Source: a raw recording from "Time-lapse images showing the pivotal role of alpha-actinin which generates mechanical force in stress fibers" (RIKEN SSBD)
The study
The authors express in mouse C2C12 myoblasts either an shRNA against all four isoforms of the actin crosslinker alpha-actinin (knockdown) or a non-targeting shRNA. They record stress fibers by confocal time-lapse, GFP-actin by FRAP, and sparse migrating cells by phase contrast on fibronectin-coated glass or 2.3 kPa gel.

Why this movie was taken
It is one of several recordings in a single-cell migration assay set up to compare control and knockdown cells on stiff and soft surfaces. These are live control cells (non-targeting shRNA), seeded sparsely on soft (2.3 kPa) fibronectin-coated polyacrylamide gel and grown overnight. Grey is phase contrast (37 C, 5% CO2); there is no fluorescent marker. Single panel, 0.441 µm per pixel, field 353 x 265 µm; 25 frames, 10 min apart, 0 to 240 min. No stimulus or drug is recorded. Seven focal planes 2 µm apart were taken; only the sharpest overall is shown throughout. Contrast is fixed, so bright halos can clip; drift and background are uncorrected. Stationary blurred rings or shading, and whole-field brightness changes, are probably optical or instrumental (inferred). The recording was not selected for any event.

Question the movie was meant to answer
How do individual control myoblasts on a soft surface behave over 4 h, in position and shape, as a reference for the other conditions?

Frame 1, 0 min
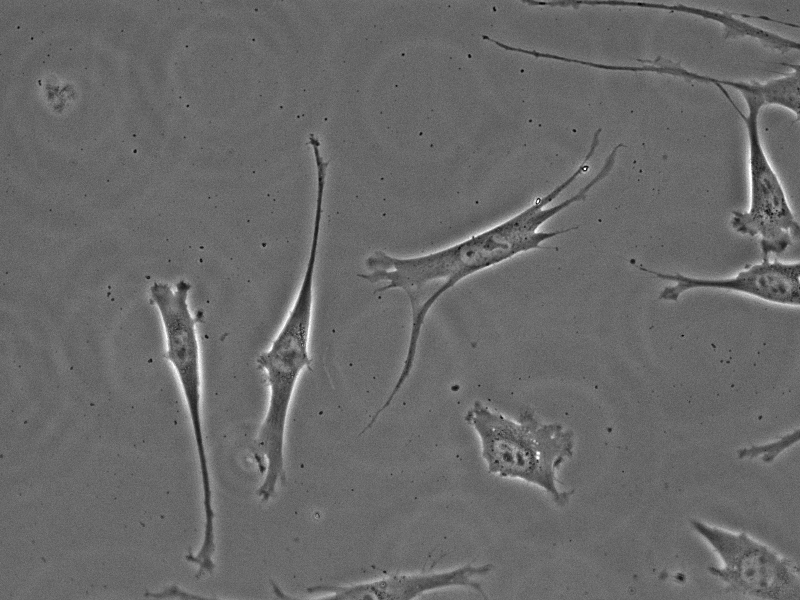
These mouse C2C12 myoblasts, muscle precursors that have not yet fused, crawl by pushing out actin-rich protrusions, gripping fibronectin through integrins, and pulling the body and rear forward with myosin II. In other work, alpha-actinin crosslinks the actin filaments of stress fibers and so affects how force reaches the adhesions and the substrate (PMC11347286). These control cells keep their alpha-actinin, and the 2.3 kPa gel offers much less resistance than glass. The movie will show how such cells move and change shape, as the reference for the knockdown.

After a night on the gel the cells are attached and mostly elongated rather than broadly spread, with varied shapes. The leftmost cell looks polarized: its nucleus lies near a wide, two-lobed end with ruffled tips, and a thin process runs from the other end to a small splayed foot, for a length of about 125 µm. Its neighbour, roughly 160 µm long, is bipolar, with small protrusions beside the nucleus. The central cell has several branched arms, probably pulling against one another, while a compact cell below it ruffles at several edges. Cells at the right lie close enough to touch, so they may not behave as isolated cells. The wide ends are probably fronts, but one frame cannot show direction.

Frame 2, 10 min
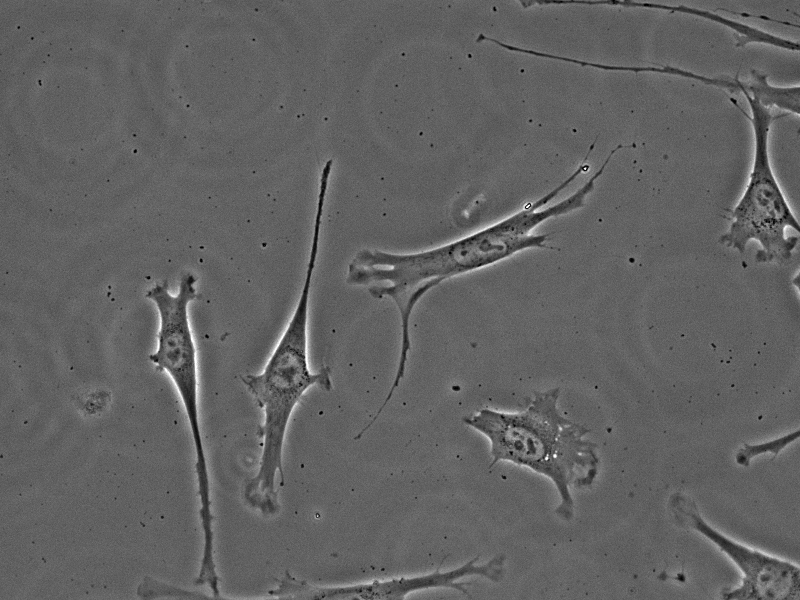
Several cells now show their direction by protruding at one end while releasing the other. The bipolar cell second from the left pulls in its long upper process by about 14 µm, and the splayed tip becomes a thin point. Meanwhile its lower end fans into a ruffled lamella, its nucleus shifts about 8 µm the same way, and lateral protrusions enlarge beside it. Actin assembly probably drives the front, while myosin contraction and adhesion release free the rear. The branched central cell likewise fills out its left end as its opposite arms thin.

The fastest change is at the right: a cell that had reached far leftward leaves the field almost completely, nucleus included. The tip of its long process goes back by at least 70 µm, past a dark speck that already lay at the tip and stays behind. Sudden detachment and recoil of a tensed process is likely, although 10 min sampling hides the sequence.

The leftmost cell's foot advances about 11 µm outward, so that end is not simply a passive tail.

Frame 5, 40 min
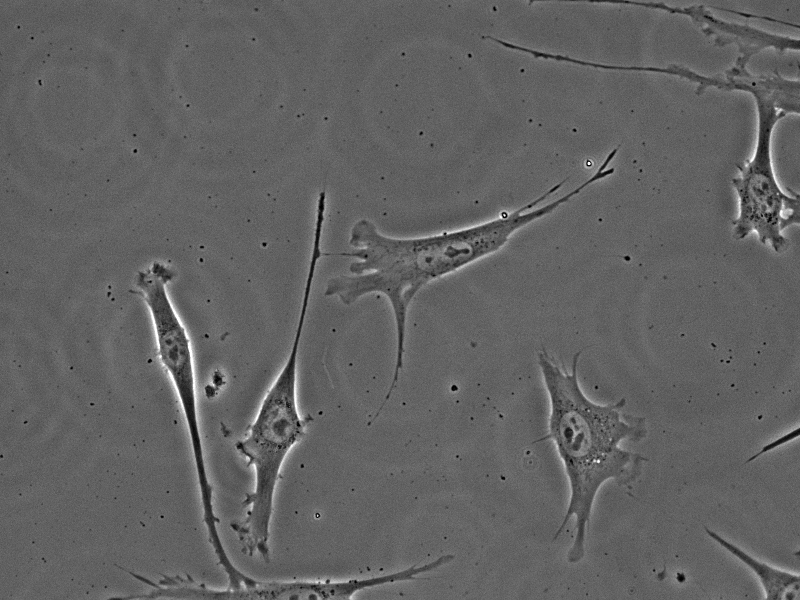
The bipolar cell is migrating persistently, but its front and rear are poorly matched. Its nucleus travels about 26 µm in 30 min and its ruffled lower end advances about 20 µm, while the tail tip follows by only about 14 µm. The tail therefore stretches, probably because rear adhesions release more slowly than myosin pulls the body forward.

The central cell drives its left lobe into that tail by 30 min. By 40 min the lobe has withdrawn, leaving a thin thread still bridging the two cells, while its lower lobe pushes further out. This resembles contact inhibition of locomotion, though ordinary protrusion turnover could look the same.

The compact cell repolarizes: it retracts its left point, passes through a many-pointed stage at 20 min, then elongates along a new axis as its nucleus moves about 23 µm. The leftmost cell merges its two lobes but its nucleus barely moves; its foot now meets the cell below, so opposing pulls may hold it in place.

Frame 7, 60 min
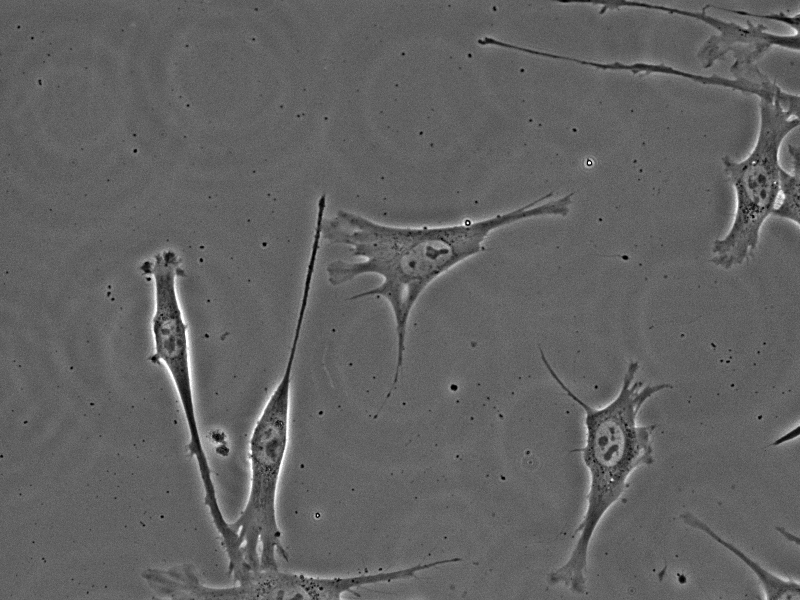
The bipolar cell has run into its neighbours, and its front is engaging them rather than recoiling. By 60 min its ruffled lower end has split into several strands meeting the cell below and the foot of the leftmost cell. Its nucleus advances about 9 µm while the tail tip barely moves, and the protrusions beside the nucleus, still present at 50 min, are gone, probably because tension along the cell suppresses side protrusions.

The central cell loses its thread to that tail, then its upper left lobe advances about 12 µm back to it. Its opposite arm shortens about 29 µm, mostly in the first 10 min, and the nucleus moves about 9 µm toward the tail. This weakens my contact-inhibition reading: the earlier withdrawal was more likely ordinary protrusion turnover.

The compact cell's nucleus moves about 15 µm away from its old left corner, whose tip stays put and thins into a fibre, suggesting rear adhesions that have not yet released. Its lower process meanwhile lengthens and fans out.

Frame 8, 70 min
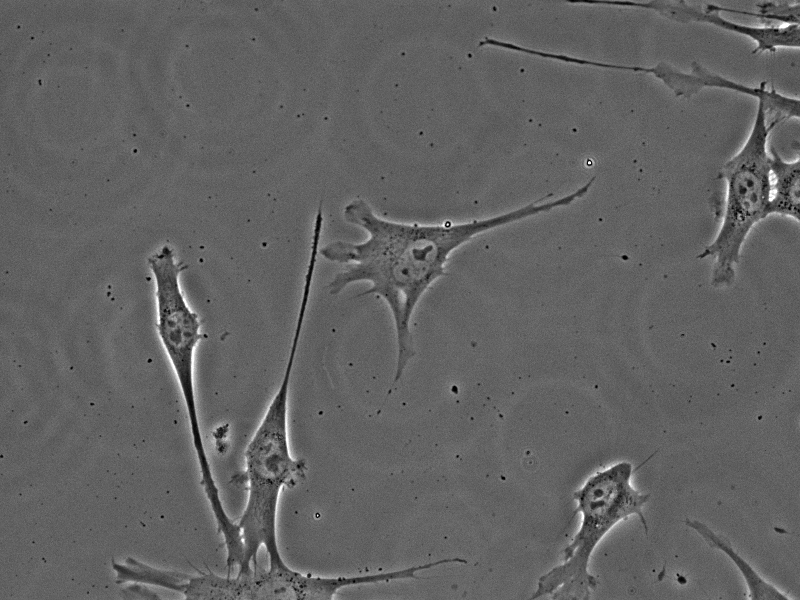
The compact cell has released its rear and moved in one fast step. Its nucleus jumps about 24 µm toward the lower process, and the pointed processes at the opposite end pull in along with the thin fibre at the old left corner, so that edge retreats about 44 µm. The lower end broadens into a ruffled lamella, confirming it as the front. Myosin-driven tension probably built up until the rear adhesions gave way.

The bipolar cell also starts to release its tail, but only by a small step: its nucleus advances about 7 µm and the tail tip about 8 µm, leaving a fine retraction fibre where the tip had been. Ruffled protrusions reappear on both sides of its nucleus at the same time. That is compatible with my idea that tail tension suppresses them, but one coincidence cannot test it.

The central cell's broad left front divides into separate lobes; the upper withdraws from the neighbour's tail while the middle one reaches toward it. Its opposite arm re-extends about 12 µm, so its polarity remains unsettled. The cell at the lower edge pushes its left process outward about 15 µm.

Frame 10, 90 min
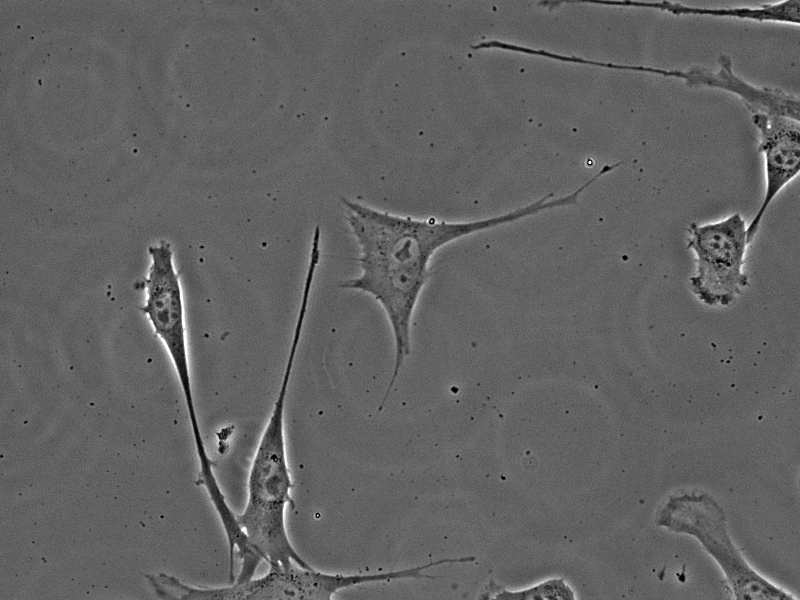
Two contact-prone cells at the right move apart on opposite headings but stay joined by one process. The lower cell's nucleus moves about 28 µm away while its upper process, which had reached the cell above, retracts entirely into a compact body with a ruffled front. Its neighbour's nucleus shifts about 16 µm the other way, and its trailing side is drawn into a thin process that still meets the lower cell. This could be contact inhibition with the contact not yet released, or simply rear release in cells already pulling apart.

The compact cell keeps its polarity and runs almost out of the field, its rear following by about 59 µm, so it now moves without a stuck tail. The bipolar cell's tail keeps following, though a little more slowly than the body: the tip advances about 7 µm and the nucleus about 10 µm, suggesting gradual adhesion release.

The leftmost cell's nucleus moves about 13 µm away from its foot, which still overlaps its neighbours, so my idea that opposing pulls hold it in place no longer fits. The central cell withdraws its left lobes into a concave edge between two pointed corners, probably tensed between adhesions, while its other arms lengthen as thin tips. Its nucleus turns by about 40° to line up with the lower arm, probably because the balance of pulls on it has changed.

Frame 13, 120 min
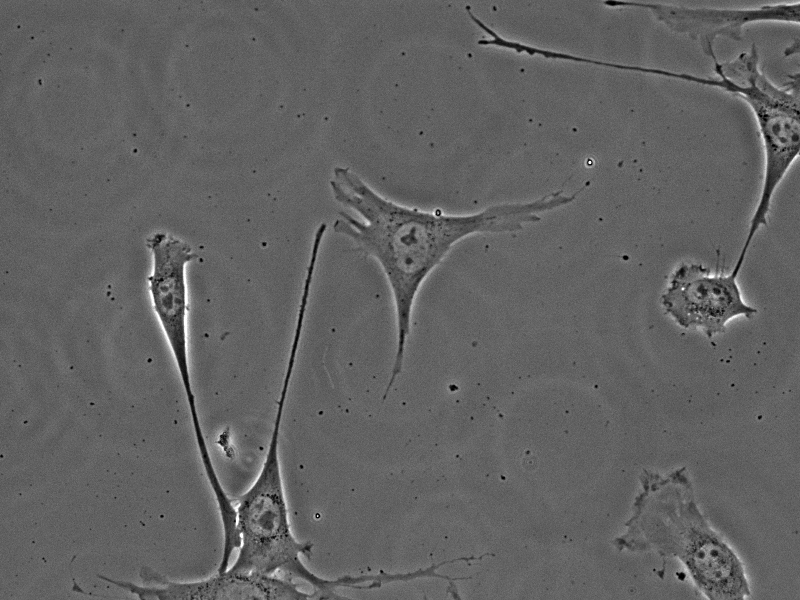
The pair at the right stays joined while moving further apart: the upper cell's process still reaches the lower cell. As the lower and upper nuclei move about 20 and 10 µm in opposite directions, the span from the upper nucleus to the contact stretches from roughly 40 to 70 µm, so the contact is probably adhesive and under tension. The lower cell is first drawn to a point at the contact while ruffling on the far side, then spreads and ruffles around much of its edge, leaving fine retraction fibres near the contact. Its polarity is loosening rather than settling into a clean escape.

The bipolar cell's tail holds again: its nucleus advances about 15 µm while the tip scarcely moves, so the earlier catch-up was only transient adhesion release.

The central cell replaces its concave left edge with new finger-like lobes, one almost at that tail tip, as its opposite arm shortens and broadens. With its nucleus shifting only about 5 µm, competing protrusions still give little net migration. By contrast, the cell at the lower right fans out one broad ruffled front, and its nucleus follows about 25 µm.

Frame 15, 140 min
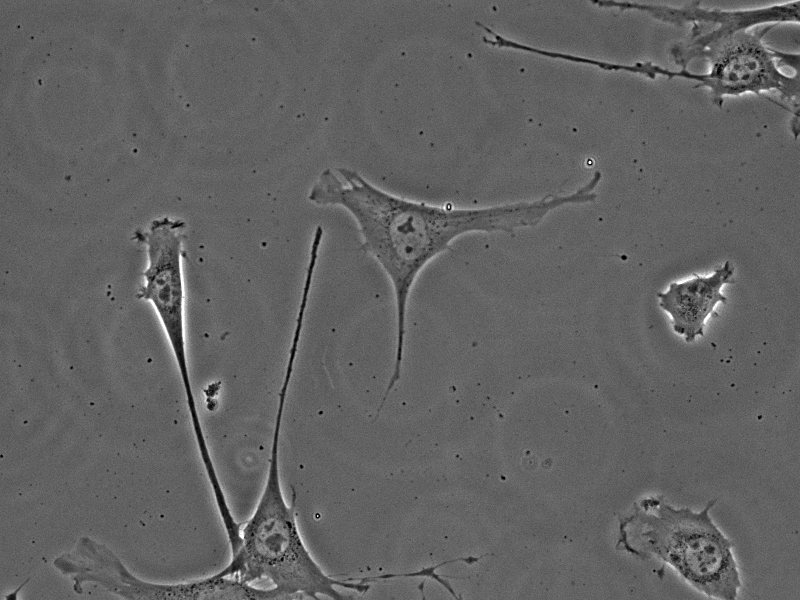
The taut link between the two right-hand cells breaks, and both recoil, which supports reading it as an adhesive contact under tension. Within 10 min the upper cell pulls its process in by about 60 µm. Its nucleus then moves fastest, about 25 µm by 140 min, toward and against the cell above, probably drawn by its remaining adhesions. The lower cell rounds up by 130 min with retraction fibres still attached, then respreads with spiky edges and almost no net travel. Rounding for division is unlikely, since it respreads as one cell; contraction after sudden adhesion loss is the better guess.

The cell at the lower right stalls: its broad front folds back by about 14 µm and its nucleus shifts only about 6 µm. The central cell gathers its left fingers into one lobe but also extends its opposite arm, so its polarity stays split. The bipolar cell's tail still holds while its nucleus advances about 10 µm, and the cell beneath it spreads its left process about 19 µm as a broad lamella.

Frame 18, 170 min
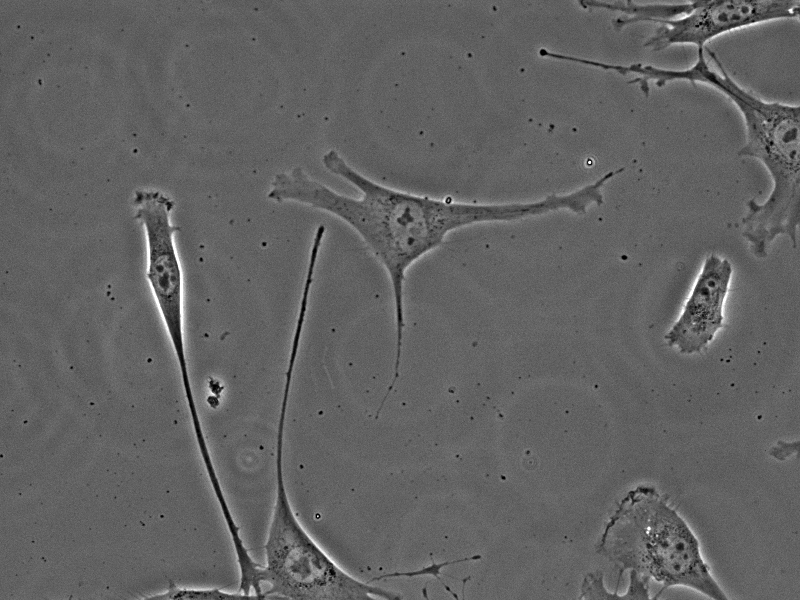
A new cell crawls in at the right while the myoblast above it leaves. The newcomer's ruffled lamella leads, its nucleus follows by about 12 µm between 160 and 170 min, and a short bridge still joins it to the departing cell, whose nucleus moves about 24 µm away. The long process beneath them retracts about 30 µm and ends in a swollen tip. It now runs into the newcomer, so it may be that cell's trailing arm.

The cell whose link broke elongates by 150 min, ruffling at both ends with little nuclear travel: it has recovered protrusion but not one front.

The leftmost cell stretches by about 25 µm. Its head advances while its foot shifts about 14 µm alongside the bipolar cell, perhaps dragged by their contact. The bipolar cell's nucleus moves about 17 µm, yet its tail tip stays fixed. The central cell extends arms both ways without net travel.

The lower-right cell's stall was temporary: it remodels its lobes into a broad front and its nucleus moves about 11 µm.

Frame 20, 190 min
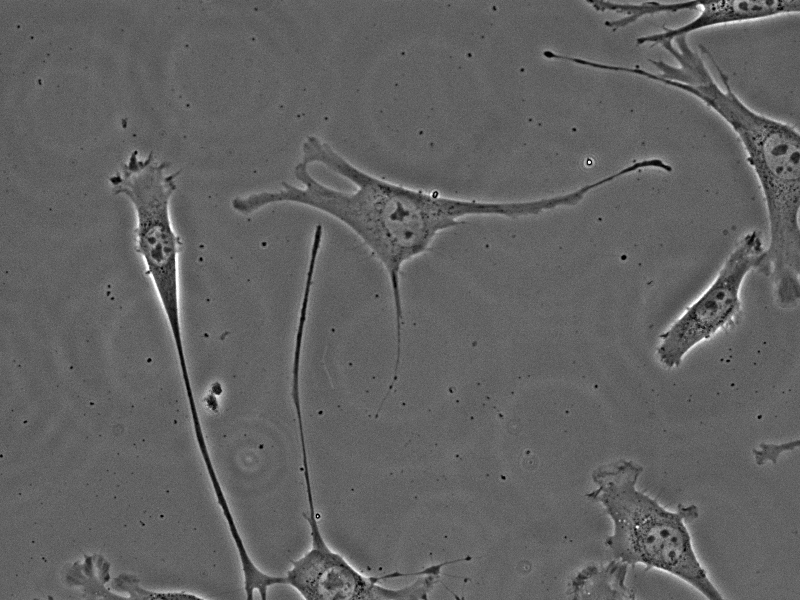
The right-hand newcomer advances while its old contacts are remade. Its nucleus moves about 11 µm and its front about 22 µm, while the process with the swollen tip, now clearly its trailing arm, stays anchored. Its bridge to the departing cell is gone by 180 min, but a small lamella there splits into fingers reaching that cell again by 190 min. The cell whose link broke extends about 19 µm to meet the newcomer's flank; neither recoils, so contact does not immediately inhibit protrusion here.

The bipolar cell's nucleus advances another 17 µm from its fixed tail tip, thinning the tail nearest the body. A strand now stretches from it to the leftmost cell's foot, supporting adhesion between them, while that cell's nucleus moves about 14 µm the other way. The cell beneath them extends a ruffled lamella outward as its near end retracts.

The central cell lengthens both opposing arms about 16 µm, with little net travel. The lower-right cell's broad front breaks into narrower lobes, so its recovery was brief.

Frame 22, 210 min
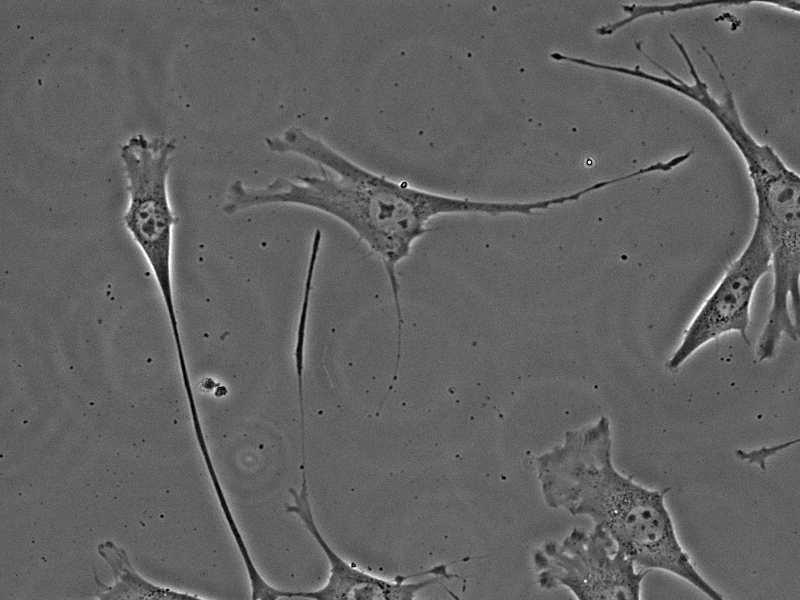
The right-hand pair turns touch into an extended contact. By 200 min the cell whose link broke flattens its ruffled end along the newcomer's flank and its nucleus moves about 10 µm toward it, while the opposite end narrows to an almost stationary point. Contact has probably selected its front. The newcomer keeps going: its nucleus advances about 20 µm and its lower end about 27 µm, forking. As the cell above leaves, the newcomer's fingers toward it thin into fine strands.

The bipolar cell moves another 13 µm or so, drawing its tail into a thread behind a thicker, still-anchored distal segment. New fingers sprout at the tail's base, so detachment of that segment looks possible but has not happened.

The lower-right cell rebuilds a broad lamella, advancing about 25 µm, so its lobed phase was part of repeated front remodelling. Another cell spreads in beside it without visible recoil.

The central cell webs its left arms together but still lengthens the opposite arm.

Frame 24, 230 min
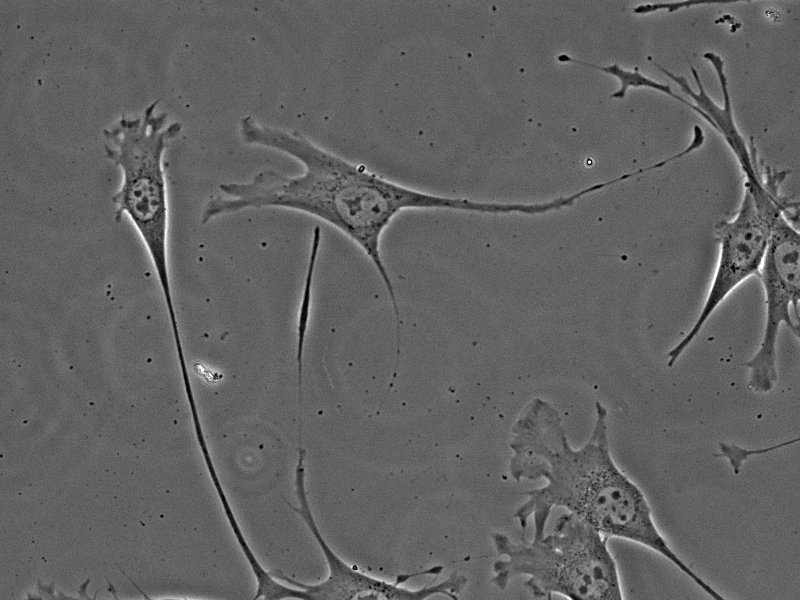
The two contacting cells at the right slide past each other. The once-recoiled cell's nucleus moves about 21 µm up its neighbour's flank while its far tip stays fixed, drawing that end into a tapered tail. This supports my guess that contact set its front. The newcomer's nucleus moves about 29 µm the other way, faster than its lower lamella, so its body is catching up with its front, while the tip of its trailing arm slips only about 4 µm and the arm sprouts a new lobe. Neither cell recoils.

The central cell finally gains some net polarity: its left lobes advance 11-14 µm and its nucleus follows by about 11 µm. Its ruffled lower corner smooths into a taper, and the long opposite arm becomes thin and beaded with a club-shaped tip. That tip still creeps outward by about 10 µm, so the arm is only beginning to look like a tail rather than a rival front.

The bipolar cell's distal tail remains anchored, but the fingers at its base merge and extend about 15-20 µm back along the thread, so detachment is not inevitable.

The lower-right cell's nucleus advances about 15 µm as its lamella again splits into lobes; its neighbour's front advances too.

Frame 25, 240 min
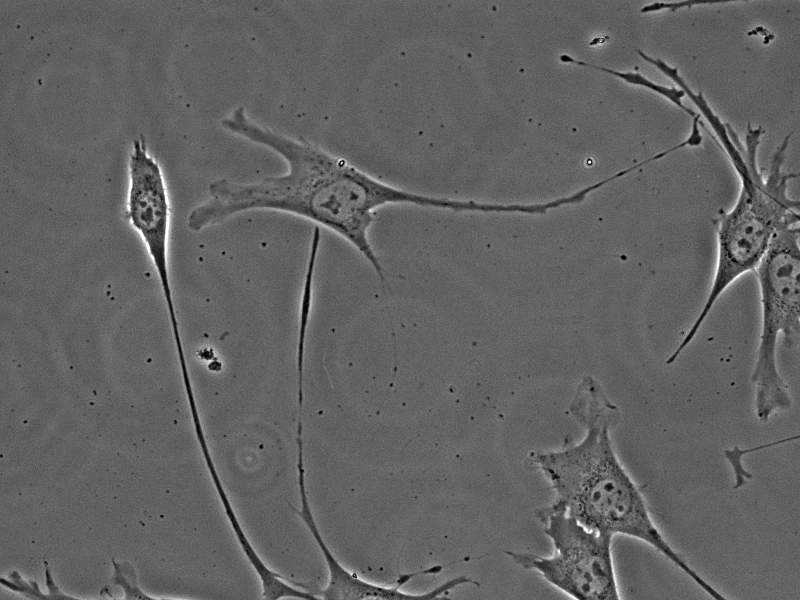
The leftmost cell loses its front just as the central cell consolidates its own. The leftmost cell's ruffled fan collapses into a narrow spiky end, retreating about 14 µm, and its nucleus slips back about 5 µm toward the foot. Front adhesions probably gave way against tension in the long tail.

The central cell's nucleus moves about 11 µm and its left lobes 7-9 µm. Its lower corner shortens to a stub with faint retraction fibres, while the long arm stops advancing, its tip now touching the newcomer's trailing arm. This supports that arm being a tail, although the contact itself could have stopped it.

The bipolar cell's tail tip has not moved, but cytoplasm thickens the thread and the distal bulge thins, so detachment looks less likely.

The lower-right cell swaps its side lamella for a fan about 11 µm further along another process, as its neighbour's lamella shrinks to a point. The newcomer's front advances about 14 µm.

Over 4 h, these controls protrude readily but often travel less than they protrude, probably because of slow rear release and contacts.

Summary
These control myoblasts move by ruffling protrusions, adhesion and contraction, but front, body and rear often move out of step. The bipolar cell shows it best. Its nucleus travels about 100 µm by 190 min, while its tail tip covers about 40 µm, all by about 90 min, then stays fixed to 240 min. The leftmost cell stretches from about 125 to 210 µm as its head advances and its foot shifts the opposite way, before its front collapses at 240 min. The compact cell repolarizes, releases its rear by 70 min and nearly leaves the field by 90 min. The central cell's nucleus moves about 25 µm in the first hour, gains only about 20 µm from 60 to 190 min while competing arms extend, then commits to one side and moves about 30 µm by 240 min. At the right, a taut link between two cells breaks between 120 and 130 min. The lower cell rounds, respreads and later slides along the newcomer. Myosin tension against slowly releasing adhesions probably explains much of this, but neither was imaged.

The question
Partly answered. On soft gel, control cells remain mostly elongated and protrusive but vary widely. Some keep a heading (bipolar cell, 0–190 min), some hesitate (central cell, 60–190 min), and some release their rear abruptly (compact cell, 60–90 min). The leftmost nucleus ends about 60 µm from its start and the central one about 70 µm. Specks on the gel away from cells stay within about 0.6 µm, so drift is negligible. A second control recording on this gel also shows long-lived thin processes and a thin link stretching between two parting cells, so these behaviours are not peculiar to this field. The answer stays limited because there are few cells, several leave or enter, and many touch (60, 120, 190 and 240 min), so they are not fully independent. This movie alone cannot show an effect of softness or alpha-actinin; that needs the glass and knockdown recordings.

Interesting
1. The bipolar cell's tail thins near the body but keeps a thicker distal segment, whose cytoplasm partly redistributes by 240 min. Persistent rear adhesion is likely; the mechanism is unknown. Imaging paxillin, with calpain or myosin inhibition, would test whether adhesion turnover or contraction limits release.

2. Cells form contacts that bear load. I am fairly confident of this from the link's stretching and recoil, but not of its molecules. In neural crest cells, tension built up across a contact that depends on N-cadherin drives separation after collision (PMC5988567); something similar could act here. After meeting the newcomer by 190 min, the recoiled cell polarizes along its new neighbour, perhaps an early step in myoblast alignment; this is one case. Cadherin imaging or blocking, laser cutting of links, and isolated-cell controls would test it.

3. The central cell's retracting lower arm leaves faint beaded material along its former path at 240 min. It is very probably cell-derived: the beads were absent at 0 min, lay along the living arm by 170 min, and stayed almost in place as the arm withdrew. In other cells, retraction fibres bear vesicles (migrasomes) at their junctions and tips and these are left behind (PMC11473597), but phase contrast cannot identify them here, and I am unsure of any function. A membrane dye, integrin staining and tracking of cells crossing the trail would test this.

